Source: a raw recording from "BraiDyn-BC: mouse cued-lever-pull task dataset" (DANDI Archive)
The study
25 water-restricted, head-fixed mice were trained over 15 sessions to pull a lever with the right forelimb within 1 s of a tone and hold it for a water drop, while activity across the dorsal cortex was imaged.

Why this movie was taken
It is one of many sessions collected to link cortex-wide activity to behaviour during learning, so this excerpt may be uneventful. Awake female VGluT1-Cre::Ai162 mouse VG1-GC#127, 214 days old, training day 13. Excitatory neurons express GCaMP6s, imaged through the intact skull; the signal is population calcium, not single cells. Olfactory bulbs at top, visual cortex at bottom, left hemisphere on the left. Left panel: blue-excited fluorescence. Right panel: blue minus violet dF/F, against each pixel's 25th percentile in the clip (-6.5% black to +26.6% white; brighter = more active); some blood-flow signal remains on vessels. Clip 0-59.4 s, 199 frames, about 0.3 s each (9 raw frames averaged), so faster changes are blurred. No spatial scale. Tones (0.2 s): missed at 3.8 and 24.7 s, successful pull at 31.2 s; water at 31.8 s. Other lever pulls, mostly brief and with licking, occur throughout; the longest is 31.8-34.8 s.

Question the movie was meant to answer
How does activity across the dorsal cortex relate in time and place to tones, lever pulls, licking and reward in a trained mouse?

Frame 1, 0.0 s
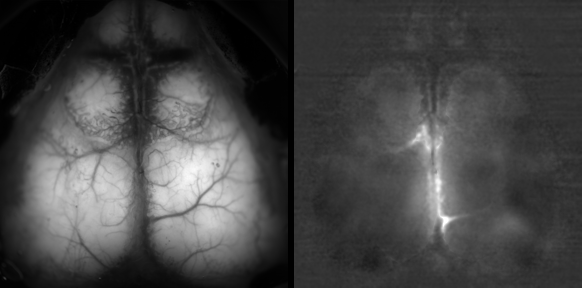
The dorsal cortex of an awake mouse is seen through the skull, from the olfactory bulbs back through frontal motor, somatosensory and retrosplenial areas to visual cortex. Its glutamatergic neurons carry GCaMP6s, which brightens as calcium enters firing cells and decays over roughly a second, so each patch sums the spiking and dendritic input of many cells, weighted toward superficial layers. In other work, reaching and licking engage frontal and sensorimotor cortex, often in both hemispheres, because motor commands, sensory feedback and arousal spread through long-range connections. Thirteen days of training should have linked the tone to a right forelimb pull, controlled mainly by left motor cortex; the clip tests how tones, pulls, licking and water map onto this activity.

No tone has sounded, but the mouse is recorded pulling the lever and licking as the clip opens, so this is not a resting state. Most of the cortex is still near its low baseline; excitatory neurons are slightly more active in both frontal areas and in a small patch of right posterior cortex, probably visual, which fits an uncued movement. The strongest signal follows the superior sagittal sinus and the veins draining into it, so it most likely reports blood volume or flow left after violet subtraction, not firing; the weaker glow over flanking retrosplenial cortex could be either.

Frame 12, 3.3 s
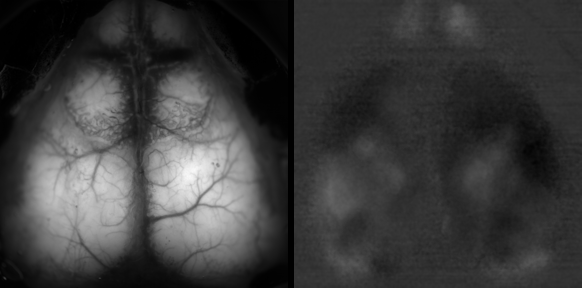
Excitatory neurons across both hemispheres go through a burst of activity and then quieten, all before the first tone. The burst follows an uncued lever pull recorded until 0.5 s, with licking until 2.6 s, so movement and its sensory feedback are the likely cause. By 0.6-1.2 s calcium has risen broadly in frontal and sensorimotor cortex and in left visual cortex; the probable limb areas peak at about 10% on both sides near 1.2 s, after the lever is released. By 2.1 s most areas are at or below baseline, while two matching lateral patches, stronger on the right, stand out, probably whisker somatosensory cortex.

At 2.4 s, as licking ends, these patches are joined by medial frontal cortex and paired retrosplenial strips on both sides. That pairing could accompany whisking or facial movement, with callosal links helping coordinate the two sides, but whisking is not recorded. It fades by 3.0 s, leaving moderate patches in both limb areas, while anterolateral cortex, especially on the right, falls below baseline.

The sinus signal fades to about a fifth by 1.2 s while cortex is active, then returns at 2.4 s as licking ends, supporting a vascular origin.

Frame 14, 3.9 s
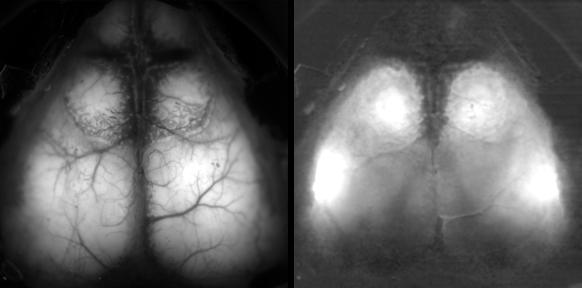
Excitatory neurons in frontal motor and lateral cortex of both hemispheres are recruited together, within about 0.6 s, around the time of the tone the mouse will miss. Calcium climbs at 3.6 s and again at 3.9 s, reaching about 23% in frontal cortex and 26% or more in two lateral patches, with the left side ahead at first. Anterolateral cortex swings from below baseline to strongly active, medial cortex rises modestly, and posterior visual cortex stays low.

The lateral patches probably include whisker, orofacial or secondary somatosensory cortex, perhaps the edge of auditory cortex. No lever pull or lick is recorded between 2.6 s and this burst, so neither explains it. An orienting or startle-like twitch fits better: in other mice, tones trigger brief whisker movements with a whole-body twitch, nearly identical to spontaneous ones (PMC13326863). Because the frame at 3.6 s holds only the first moments of the tone yet is already bright, the recruitment may have begun just before the sound.

Fine vessel and tissue edges sharpen, which also suggests a small body twitch, but the in-plane shift is far too small to produce the brightening.

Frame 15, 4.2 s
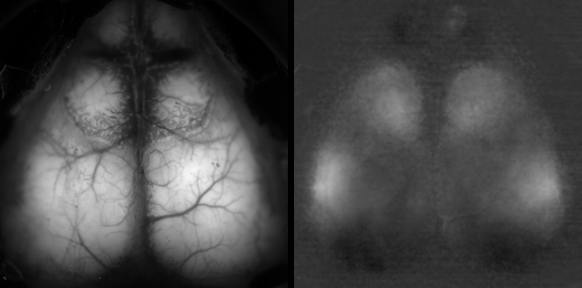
The burst around the missed tone ends almost as fast as it began: excitatory drive drops in both hemispheres within about 0.3 s, although the 1 s response window is still open. Frontal motor cortex falls from about 23% to 8% with the left still slightly ahead, medial sensorimotor cortex returns close to baseline, and posterior visual cortex dips just below it. The paired lateral patches outlast the rest, so sensory or orofacial input may be lingering there, or they may simply be decaying from a higher peak. No lever pull or lick is recorded during the burst, so a brief, unsustained volley, such as a passing orienting or startle-like response, fits better than an executed pull.

Such a steep fall is quick for GCaMP6s, which usually takes longer to release calcium. The uncorrected blue-excited signal rises and falls to the same extent, and the brain shifts too little to matter, so the burst itself is real; blood arriving after it may have hastened the fall.

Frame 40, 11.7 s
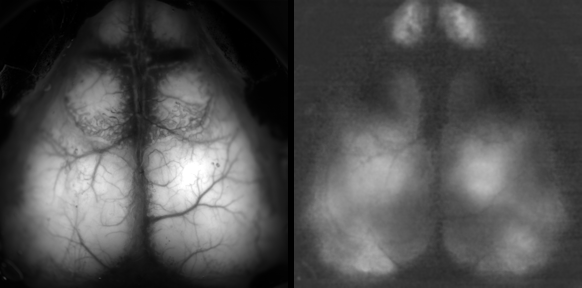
With no tone in this interval, the cortex sinks after the burst and is then driven by three uncued lever pulls. At 4.5-4.8 s excitatory neurons in frontal, lateral and limb cortex fall far below baseline while visual cortex, more on the right, becomes active. The mouse then pulls and licks at about 5.0 s, 1.2 s after the tone and so just too late for reward. By 6.6 s frontal and lateral cortex are still low, leaving weak retrosplenial and visual signal.

The frontal-lateral pairing returns weakly with the next pull and licking bout, stronger on the right laterally at 7.8 s, and again on the left at 9.3 s with no contact recorded, so it does not need a cue. After a third pull at 10.3-10.6 s, both sensorimotor cortices, probably limb and trunk areas, climb to 15-18% at 11.4 s, with lateral visual cortex; by 11.7 s anterolateral frontal cortex has dropped to baseline or just below. Activity so long after release suggests sensory feedback or further postural movement, and the load sensor does report more body movement at 10-12 s. Raw fluorescence brightens in right sensorimotor cortex too, supporting a calcium rise.

The sinus brightens at all three pulls, so its blood signal is tied to the movement. The olfactory bulbs darken with the last two and flare about a second later, so their signal may be partly vascular, which weakens a sniffing reading.

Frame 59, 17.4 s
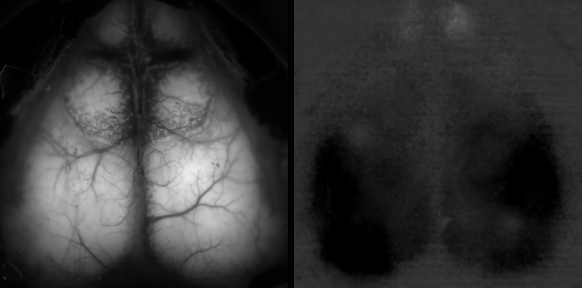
With no tone sounding, two uncued lever pulls drive most of this interval, each followed by activity in the limb areas. The sensorimotor areas, probably limb and trunk, are back near baseline by 12.6 s, while the paired lateral areas are active, more so on the right. During a pull with licking at 13.4-14.4 s the sinus and flanking retrosplenial cortex brighten first, and the limb areas on both sides build to about 13% by 14.4 s.

At 15.6 s lateral and frontal cortex fire strongly, just ahead of another pull with licking at 15.9-16.4 s, and at 15.9 s the activation becomes near-global, the largest so far, with left visual cortex above 20% and the sinus flaring. Frontal and lateral cortex fall first, so the limb areas dominate again at 16.5 s. This order, frontal-lateral before limb, fits a motor command followed by sensory feedback, probably shared by callosal and thalamic inputs.

By 17.4 s lateral cortex on both sides and left visual cortex drop far below baseline, and raw fluorescence dims in right sensorimotor cortex. Neurons there have probably paused after the burst, though delayed blood inflow that violet subtraction missed could deepen the trough. The bulbs are bright with sensorimotor activity at 14.4 and 16.5 s, for unclear reasons.

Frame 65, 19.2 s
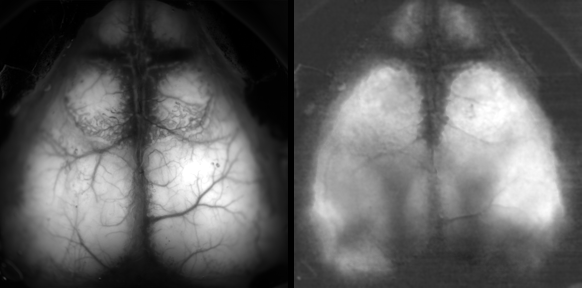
Excitatory neurons across both hemispheres fire together in the most abrupt burst so far, ending about 1.8 s of mostly low activity with no tone. Lateral cortex partly recovers from its trough by 17.7 s as a weak medial and retrosplenial signal passes with a momentary lever movement, then the right side dips again at 18.3 s. From 18.6 s anterolateral frontal cortex on both sides and a right lateral patch rise weakly while central and posterior cortex stay below baseline. These leading sites are then among those that surge within 0.3 s at 19.2 s, to above 20% in right frontal and lateral cortex; medial parietal areas and right visual cortex join less.

No lever pull or lick accompanies the surge and the load sensor reports little body movement, so it is not the pull command. Its layout closely resembles the burst around the missed tone, so a brief spontaneous twitch of the face or body with arousal, carried by thalamic and neuromodulatory inputs, is plausible but unrecorded. Raw fluorescence brightens too, supporting a calcium rise; tissue edges outside the brain sharpen, which fits a small twitch, but the brain shifts too little to explain the signal.

The bulbs brighten from 18.3 s while sensorimotor cortex is low, so their earlier pairing does not hold.

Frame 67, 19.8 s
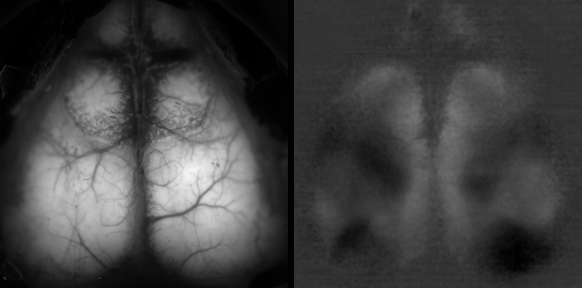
Excitatory neurons across both hemispheres stop firing together almost as abruptly as they began, so this was a brief volley rather than a sustained motor state. At 19.5 s the burst is weaker but keeps its layout, with right lateral and frontal cortex still ahead and right visual cortex already sinking. By 19.8 s nearly everything has collapsed: visual cortex on both sides, deepest on the right, and the probable limb and trunk areas lie below baseline.

Frontal cortex and paired strips from medial motor to retrosplenial cortex stay weakly active, with a faint right lateral remnant. The strips outshine the midline sinus, which favours neuronal activity there, perhaps a return of the medial network seen at 17.7 s.

The second step is steeper than the first, unlike simple GCaMP6s decay. Fading tissue edges and bulbs point to motion ending, while delayed blood inflow may deepen the troughs. Real inhibition after the volley is possible but unproven.

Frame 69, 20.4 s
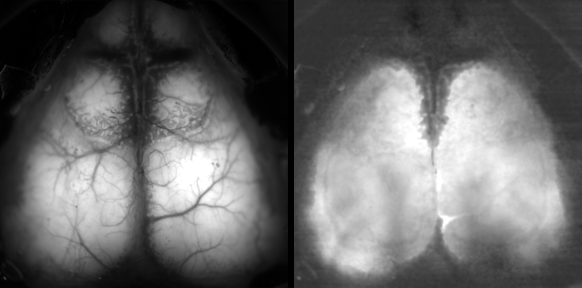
Excitatory neurons across both hemispheres fire together again only about 0.6 s after the last volley collapsed, now with an uncued lever pull and licking recorded from 20.4 s. Any inhibition that followed the last volley was therefore brief. At 20.1 s, before the recorded pull, calcium climbs in frontal, medial and lateral cortex, building on the weak medial strips, which supports reading those as neuronal and possibly preparatory. By 20.4 s the surge covers nearly the whole cortex, larger overall than any before it. Left visual cortex jumps from a trough to one of the strongest sites, while right visual cortex recovers only partly; the probable limb and trunk areas reach about 20%.

No tone sounds, so this is a self-initiated pull with licking and arousal, probably spread by thalamic and neuromodulatory inputs. Strong left medial motor activity suits a right forelimb pull, but the right side is nearly as active, as expected when licking and posture are engaged too. Raw fluorescence brightens in both hemispheres, supporting a calcium rise, although the posterior sinus and its draining vein flare as the pull begins, so blood signal probably adds to it near the midline.

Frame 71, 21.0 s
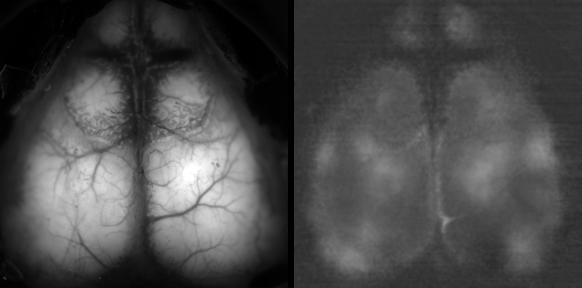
Excitatory neurons end the second cortex-wide volley within about 0.6 s, but sensory areas outlast motor ones. Frontal and left medial motor cortex fall by half by 20.7 s, while right sensorimotor cortex and left visual cortex keep nearly two thirds of their signal. By 21.0 s most cortex is only slightly above baseline, and mirrored islands remain: the probable limb and trunk areas, lateral patches (both stronger on the right) and visual cortex on both sides.

The lever is released at 20.7 s and licking stops at 20.9 s, so the limb areas stay active just beyond the recorded action, which fits sensory feedback or a postural adjustment. They sank below baseline after the first volley, which had no pull, so this is not simply a repeat of that ending. A return of the sensorimotor-visual network seen at 11.7 s, also after a pull, points the same way. The posterior sinus and draining vein stay bright as cortex quietens, again favouring blood signal there. The bulbs brighten, a change of uncertain origin.

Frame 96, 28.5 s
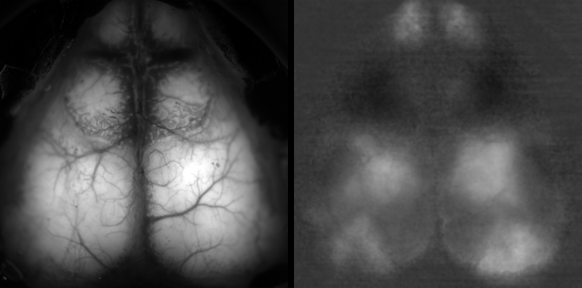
Excitatory neurons in frontal and lateral cortex answer the second missed tone with a sudden volley on both sides, yet no pull follows within the response window. Beforehand, right visual cortex is active at 22.2 s, and at 22.5 s lateral patches and medial frontal cortex fire strongly with visual cortex, with no tone, pull or lick recorded. The probable limb and trunk areas follow on both sides at 23.1-24.3 s and are fading, with frontal cortex quiet, when the tone sounds at about 24.7 s.

At 24.9 s frontal cortex jumps to about 19% and lateral cortex to about 25%, with limb areas little involved and visual cortex below baseline. The layout nearly repeats the burst at 3.9 s, and it is gone by 25.5 s. A tone-evoked orienting or startle-like twitch, which other mice make to pure tones (PMC13326863), fits this timing better than a pull command; a direct auditory response could contribute at the lateral edge.

At 25.8 s, as the response window closes, only anterolateral frontal cortex fires, while sensorimotor cortex lies far below baseline. At 26.8-27.4 s the mouse pulls and licks, too late for reward; the sinus flares, and the limb areas climb from 27.0 s and persist to 28.5 s with visual cortex, more so on the right, long after release. Raw right sensorimotor fluorescence follows, supporting calcium changes.

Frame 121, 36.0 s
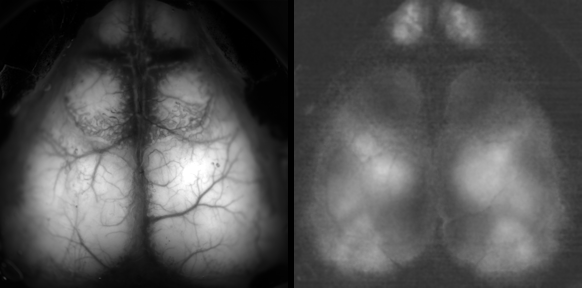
Excitatory neurons move from a weak whisker-frontal pairing to widespread activation during the rewarded trial, then into a sensorimotor state lasting about 4 s. At 30.3-30.6 s lateral patches and medial frontal cortex are active, more on the right; by 30.9 s, just before the tone, the limb areas and anterolateral cortex are at or below baseline while right visual cortex is active. The rewarded tone at 31.2 s brings no frontal-lateral volley: frontal cortex stays near 2-4% at 31.2-31.5 s, unlike the roughly 20% at both missed tones, and visual cortex, right before left, rises instead. That volley is therefore not required for a correct pull.

Pull, water and licking all begin at about 31.8 s, and by 32.4 s frontal, lateral, limb and visual areas are active on both sides, so their contributions cannot be separated. By 33.6 s frontal activity has eased and a compact left limb area stands out, about 20% against 15% on the right, fitting right-forelimb drive or feedback while the lever is held. It weakens to 12% by 34.8 s, but both limb areas strengthen again by 35.7 s, after release, while licking continues to 35.6 s; holding alone cannot explain them.

The sinus flares as the pull begins and fades during the hold, probably a blood signal tied to the movement.

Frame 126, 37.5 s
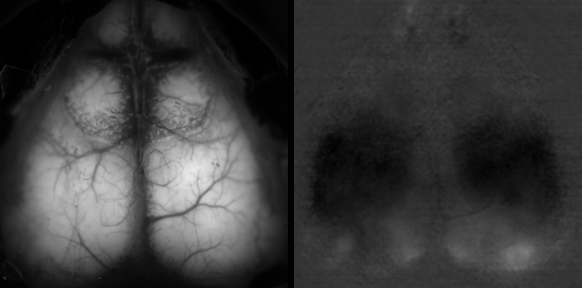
Excitatory neurons end the sensorimotor activity that followed the rewarded pull, and those areas pass into a deep quiet on both sides. The last lever and lick contacts are at 35.6 s, so this is the return from reward consumption. The shutdown is ordered: the limb areas fade first, the left slightly ahead of the right, and by 36.6 s mainly lateral patches, probably whisker cortex, remain. At 36.9 s paired medial frontal motor areas rise briefly as these patches persist, perhaps a short facial or whisking movement, since no pull or lick is recorded.

By 37.5 s limb and lateral cortex are far below baseline. The initial one-second fade could be largely GCaMP6s decay, but the later drop needs firing below its usual level, probably deepened by delayed blood inflow. Dimming raw right sensorimotor fluorescence fits either.

Visual cortex escapes the trough: its right lateral part dips at 36.9 s, then brightens by 37.5 s, suggesting renewed activity rather than leftover calcium. The bulbs fade too, their origin still unclear.

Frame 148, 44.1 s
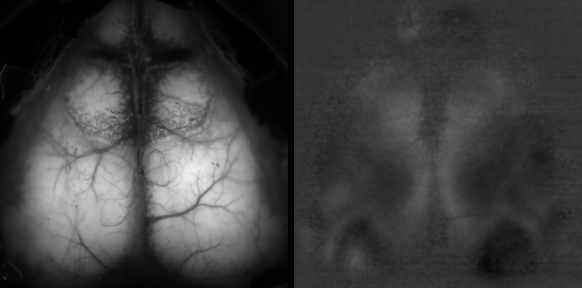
With no tone sounding, excitatory neurons recover from the post-reward quiet during an uncued pull and then pass through several distinct networks. The mouse pulls and licks at 37.9-39.1 s; the sinus flares, and by 38.7 s calcium is up across both hemispheres, strongest in visual cortex. By 39.3-39.6 s, after release, the limb areas rise to 13-15% on the right and less on the left, and raw right sensorimotor fluorescence brightens with them. At 40.8 s, with no contact recorded, activity is confined mainly to mirrored lateral and medial frontal patches, while visual cortex is below baseline. This repeats the pairing at 36.9 s and resembles the linked whisker sensory and motor areas known from other work, so a whisking bout is plausible but unrecorded.

Visual cortex then alternates between sides. After another pull at 41.6 s the left reaches about 16% at 42.3 s while the right stays low; at 43.2 s the right flares above 20% while the left fades. In rabbits, dense visual callosal links straddle the lateral border of primary visual cortex (PMC4578745); if mice are similar, most of each area could act independently.

By 44.1 s frontal cortex and paired retrosplenial strips are active as limb areas and right visual cortex sink. The strips flank a dark sinus, favouring a neuronal source. Bulbs and sinus are both bright at 38.7 s, so their earlier apparent opposition does not hold.

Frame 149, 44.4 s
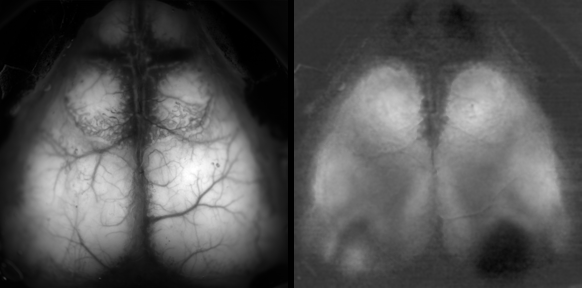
Excitatory neurons in both hemispheres are recruited into another widespread volley within about 0.3 s, with no tone to trigger it, just as an uncued pull and licking begin at 44.6 s. Frontal motor cortex, already weakly active at 44.1 s, becomes strongly active on both sides, about 16%, and lateral cortex joins. The retrosplenial strips strengthen but are overtaken, while the probable limb and trunk areas between them and lateral cortex climb only from below baseline to a modest level.

A self-initiated pull with licking and arousal is the likeliest cause, and the earlier medial and frontal activity may be preparatory. The layout closely resembles the bursts at 3.9, 19.2 and 24.9 s, which had no pull or lick, so this frontal-lateral recruitment is not specific to the forelimb action. Thalamic and neuromodulatory inputs could recruit the two sides together.

Right visual cortex lies well below baseline after its flare at 43.2 s, while a left visual patch remains active, so the recruitment is selective and not a uniform brightening. Vessel and tissue edges sharpen, consistent with a body movement, but the brain shifts too little to account for the rise.

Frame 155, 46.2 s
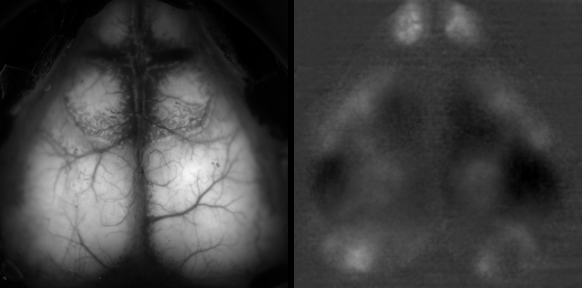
Excitatory neurons complete the volley and then shut down area by area as the lever is released. At 44.7 s, early in the pull, frontal and lateral cortex peak on both sides at about 22% and the limb areas join, while right visual cortex stays suppressed. Frontal cortex falls steeply by 45.0 s; a compact right lateral patch, probably whisker cortex, persists to 45.3 s. Both limb areas then stand out, the left clearest at 45.9 s, and fade by 46.2 s. As after the 20.4 s volley, they outlast motor cortex; the lever was released at 45.2 s but licking continues, so sensory feedback or posture during licking could sustain them.

By 46.2 s lateral cortex, deeper on the right, and medial frontal cortex lie below baseline. These areas were strongly active at the peak, so reduced firing or local blood inflow lagging that activity could explain the troughs. Anterolateral strips and visual cortex on both sides are active, so the quiet is not global; right visual cortex has recovered from its trough. The anterolateral strips could belong to the continuing licking.

The sinus is bright through the pull, at 44.7-45.3 s, again suggesting a blood signal tied to movement. The bulbs brighten steadily, cause unclear.

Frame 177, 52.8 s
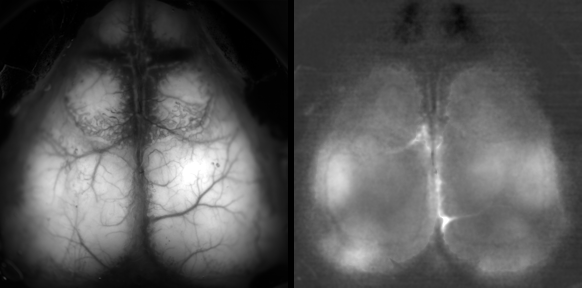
With no tone sounding, excitatory neurons pass through three uncued pulls and end in a near-global activation weighted toward sensory cortex. A pull at 46.7 s brings a sinus flare but little cortical activity. After a lull at 47.4 s, medial frontal cortex, retrosplenial strips and lateral patches, probably whisker cortex, are active together at 48.3-48.6 s, before any contact, while the limb areas sink. The whisker-frontal pairing and medial network can therefore overlap, perhaps in preparation for the pull with licking at 49.1-49.5 s. By 49.5 s activity is broad; the limb areas peak at 49.8 s, after release, and at 50.7 s remain above a frontal-lateral trough, again outlasting other regions.

Frontal cortex on both sides and right visual cortex then lead at 51.6 s. The third pull, with licking, begins at 52.5 s, and by 52.8 s both lateral patches, right sensorimotor cortex and left visual cortex dominate, with frontal cortex only moderate, unlike the volley at 44.4 s. Pulls of similar kind can thus engage frontal cortex to very different degrees; added whisking or facial movement is possible.

Raw right sensorimotor brightening supports a calcium rise. The sinus and draining veins flare at each of the three pulls, so blood signal probably lifts part of the increase near the midline; the patches are firmer neuronal evidence.

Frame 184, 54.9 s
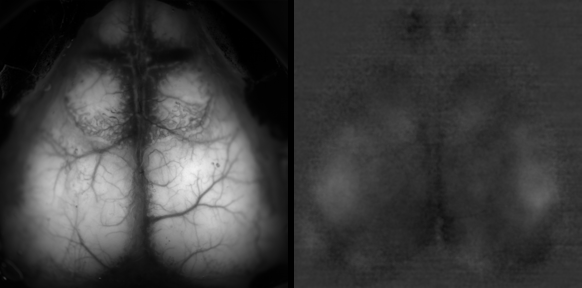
Excitatory neurons finish the sensory-weighted activation, then fall quiet in order: frontal motor cortex first, limb and visual areas next, lateral patches last. The lever is released and licking stops by 53.0 s, yet by 53.1 s right sensorimotor cortex intensifies to 18% and visual cortex is active on both sides; a compact left sensorimotor patch, probably forelimb, stands out at 53.4 s. Frontal cortex is near baseline by 54.0 s and below it by 54.3 s while these sensory areas remain active. Activity that grows after the recorded action fits sensory feedback or a postural movement better than the pull command.

The limb areas fade by 54.6 s and raw right sensorimotor fluorescence dims, consistent with firing ending and GCaMP6s releasing calcium. At 54.9 s both lateral patches are waning, the left faster, so the right is left equally prominent, alongside faint paired medial frontal activity. This may be a weak return of the whisker-frontal pairing or leftover calcium.

The sinus drops from 18% to 6% by 53.1 s, as the pull ends, while cortex stays broadly active, so the vascular contribution to the diffuse rise was probably small. The bulbs brighten and darken again, cause unclear.

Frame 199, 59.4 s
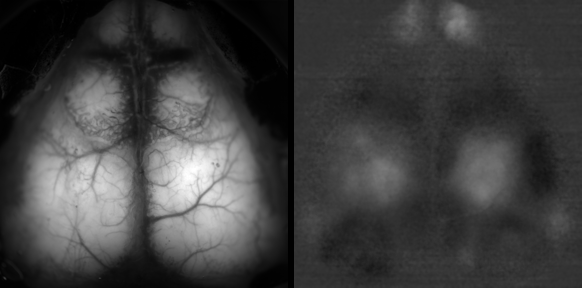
Excitatory neurons end the clip as they behaved throughout, with frontal and lateral cortex active around uncued pulls and the limb areas following. A pull with licking at 55.2-55.5 s brings a brief medial frontal rise and a sinus flare, and by 55.8 s the limb areas and visual cortex are active. These fade, and at 57.0 s anterolateral frontal and far-lateral cortex fire on both sides while limb and visual areas lie far below baseline; jaw or facial movement is plausible, but no lick is recorded then. At 57.9 s the lateral patches and medial frontal areas are active together, and at 58.2 s they surge to 12-15% with retrosplenial cortex as the last pull with licking begins, at about 58.3-58.4 s. The whisker-frontal pairing seen at 54.9 s can therefore lead into a pull. Activity broadens at 58.8 s, with raw right sensorimotor brightening, then contracts to the limb areas by 59.4 s, larger on the right, so right-forelimb drive alone cannot explain it.

The right lateral patch twice falls below baseline about 1-1.5 s after being active, fitting either reduced firing or delayed blood inflow.

These networks recur with and without tones, so the cue is not needed to evoke them; one successful trial cannot isolate tone, pull or reward responses.

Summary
Excitatory neurons across the dorsal cortex switch between a few mostly mirrored networks, probably linked by callosal, thalamic and neuromodulatory inputs, with near-global volleys in between. The clip opens during an uncued pull. Frontal and lateral cortex fire together around the first missed tone (3.9 s) and collapse within 0.3 s. After an uncued pull, the probable limb and trunk areas and visual cortex dominate at 11.7 s. A near-global volley with a pull (15.6-15.9 s) ends in a deep trough (17.4 s). Two more follow, at 19.2 s without recorded action and at 20.4 s with a pull; after the latter, sensory areas outlast motor ones (21.0 s). The second missed tone again brings a frontal-lateral volley (24.9 s), almost identical in layout to the first. Around the rewarded trial, a lull (30.9 s) gives way to widespread activation with pull, water and licking (32.4 s), a compact left limb focus during the hold (33.6 s), bilateral limb activity (36.0 s) and deep quiet (37.5 s). Pulls also accompany a frontal-lateral volley (44.4 s) and a sensory-weighted activation (52.8 s). The clip ends with both limb areas active, larger on the right (59.4 s).

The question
The movie answers it in part. Around both missed tones, frontal and lateral cortex jump to about 20-25% and fall back within 0.6 s, with no pull in time; at 3.9 s the rise may have begun just before the sound. The rewarded tone brings no such volley, only rising visual activity before the pull. The volley therefore seems neither necessary nor sufficient for a pull, and similar ones occur without tones (19.2, 44.4 s). Lever pulls, nearly all with licking, have a clearer order: frontal and retrosplenial cortex rise at onset, while both limb areas are low beforehand and reach about 9% on average 0.6-0.9 s after onset. The same limb lag appears in two earlier sessions of this mouse. The sinus flares within about 0.3 s of pull onset, probably a blood signal tied to movement. The left limb focus at 33.6 s fits right-forelimb drive or feedback, but both limb areas strengthen at 35-36 s after release, so holding alone does not explain them. With one rewarded trial, and pull, water and licking starting together, their contributions cannot be separated.

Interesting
First, missed tones evoke a brief frontal-lateral volley. It could be an orienting or startle-like twitch: in other mice, tones trigger whisker and body twitches like spontaneous ones (PMC13326863). The layout match is strong, but two tones are few; in an earlier session of this mouse, one missed tone had such a volley and another did not. Face video and many tones would test it.

Second, the limb areas follow the pull and often outlast frontal cortex (21.0, 45.9 s). This could be sensory feedback or postural movement. I am confident of the lag, less so of its cause. Aligning many pulls to limb video, then blocking forelimb afferents, would test it.

Third, the visual cortices can separate: the left is active at 42.3 s, the right flares at 43.2 s and is suppressed at 44.4 s while a left patch stays active. This could reflect unequal visual input, local inhibition or, for the trough, blood inflow that violet subtraction missed. Eye tracking, recording in darkness and electrodes would help.

